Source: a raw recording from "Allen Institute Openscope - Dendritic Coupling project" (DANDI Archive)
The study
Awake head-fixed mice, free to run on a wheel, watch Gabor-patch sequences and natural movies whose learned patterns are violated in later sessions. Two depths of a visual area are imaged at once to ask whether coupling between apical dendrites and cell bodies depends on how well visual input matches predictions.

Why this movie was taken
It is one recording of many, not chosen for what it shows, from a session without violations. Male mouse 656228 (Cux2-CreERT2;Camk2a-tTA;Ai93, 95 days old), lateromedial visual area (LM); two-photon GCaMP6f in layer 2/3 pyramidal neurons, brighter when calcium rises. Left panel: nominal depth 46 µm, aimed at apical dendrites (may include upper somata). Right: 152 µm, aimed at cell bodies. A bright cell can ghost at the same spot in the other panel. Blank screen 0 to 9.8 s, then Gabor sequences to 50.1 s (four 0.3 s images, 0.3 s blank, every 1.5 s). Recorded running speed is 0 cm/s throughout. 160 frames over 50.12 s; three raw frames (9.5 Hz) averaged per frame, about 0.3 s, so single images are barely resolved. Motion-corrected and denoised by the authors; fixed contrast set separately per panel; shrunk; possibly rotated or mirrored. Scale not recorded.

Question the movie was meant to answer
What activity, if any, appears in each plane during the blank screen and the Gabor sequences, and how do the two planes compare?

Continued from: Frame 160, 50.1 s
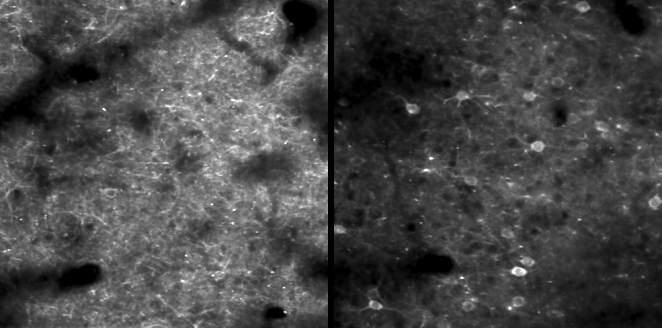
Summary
Layer 2/3 pyramidal neurons in LM integrate inputs on basal and apical dendrites, and GCaMP6f reports calcium entering with spikes or with local dendritic events. In this still mouse, both levels were sparsely active. On the blank screen, one deep soma fired at 2.2 s and again at 6.9 s, a beaded superficial neurite stayed high until about 6 s, and a set of superficial branches lit with deep processes at 5.4 and 7.6 s. Gabor onset brought no strong widespread rise. A compact superficial structure was active for seconds (13 to 18 s, with weaker episodes near 26 and 30 s), and about ten scattered superficial processes lit together at 24.3 s. Activity was richer late on. At 38.1 s at least three deep somata and an apical tuft rose together, and the tuft peaked at 39.1 s. The deep soma that had fired on the blank then peaked about every 1.5 s until 48.9 s. Most transients decayed within about a second, and the brightest deep somata barely changed, which fits high resting expression or sustained calcium.

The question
The movie answers this partly. Sparse activity appears in both planes during the blank screen and the Gabors. Superficial events involve beads, segments, occasional branches and, three times (5.4, 24.3 and 49.2 s), a dozen or so scattered sites at once; deeper ones are mostly single somata, with some processes. Most lack a clear partner in the other plane. The best shared activity is a set of superficial branches and deep processes around a blurred cell body, rising together at 5.4, 7.6, 36.6 and 44.1 s and weakly at 47.6 s. The deep soma active late had superficial neighbours at 46.0 and 48.9 s, but different ones each time. That soma peaked near eight successive sequence starts (38.5 to 48.9 s), which suggests visual drive. But it was silent for the first 28 s of Gabors and fired on the blank, and this run was noticed afterwards, so drive is unproven. Averaging could hide weak responses. Coupling within single cells and any effect of prediction also remain unproven: this is one short recording without violations.

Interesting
First, branches of the shared set were not equally engaged. The long superficial branch was strong at 5.4 and 44.1 s, weak at 7.6 s and dark at 36.6 s, while a deep partner rose each time. I am sure of the timing, less sure that it is one cell. Branch-specific invasion of the tuft, or two linked cells, could explain it. Tracing the tree through a z-stack and imaging it at higher speed would separate them.

Second, the tuft rose in two steps: with deep somata at 38.1 to 38.5 s, then further at 38.8 to 39.1 s while the deeper plane was quiet. The order is clear; a dendritic event on top of shared input and spikes from an unseen parent are both possible. Imaging soma and tuft of one traced cell, with voltage imaging if possible, would test this.

Third, one neuron went from silence to peaking near each sequence. This could be a change in the stimulus content, in arousal or in learned response, or a spontaneous rhythm, as its blank-screen events were also separated by roughly multiples of 1.5 s. I am moderately sure of the regularity, not the cause. Aligning it to the image identities over the whole session would test it.

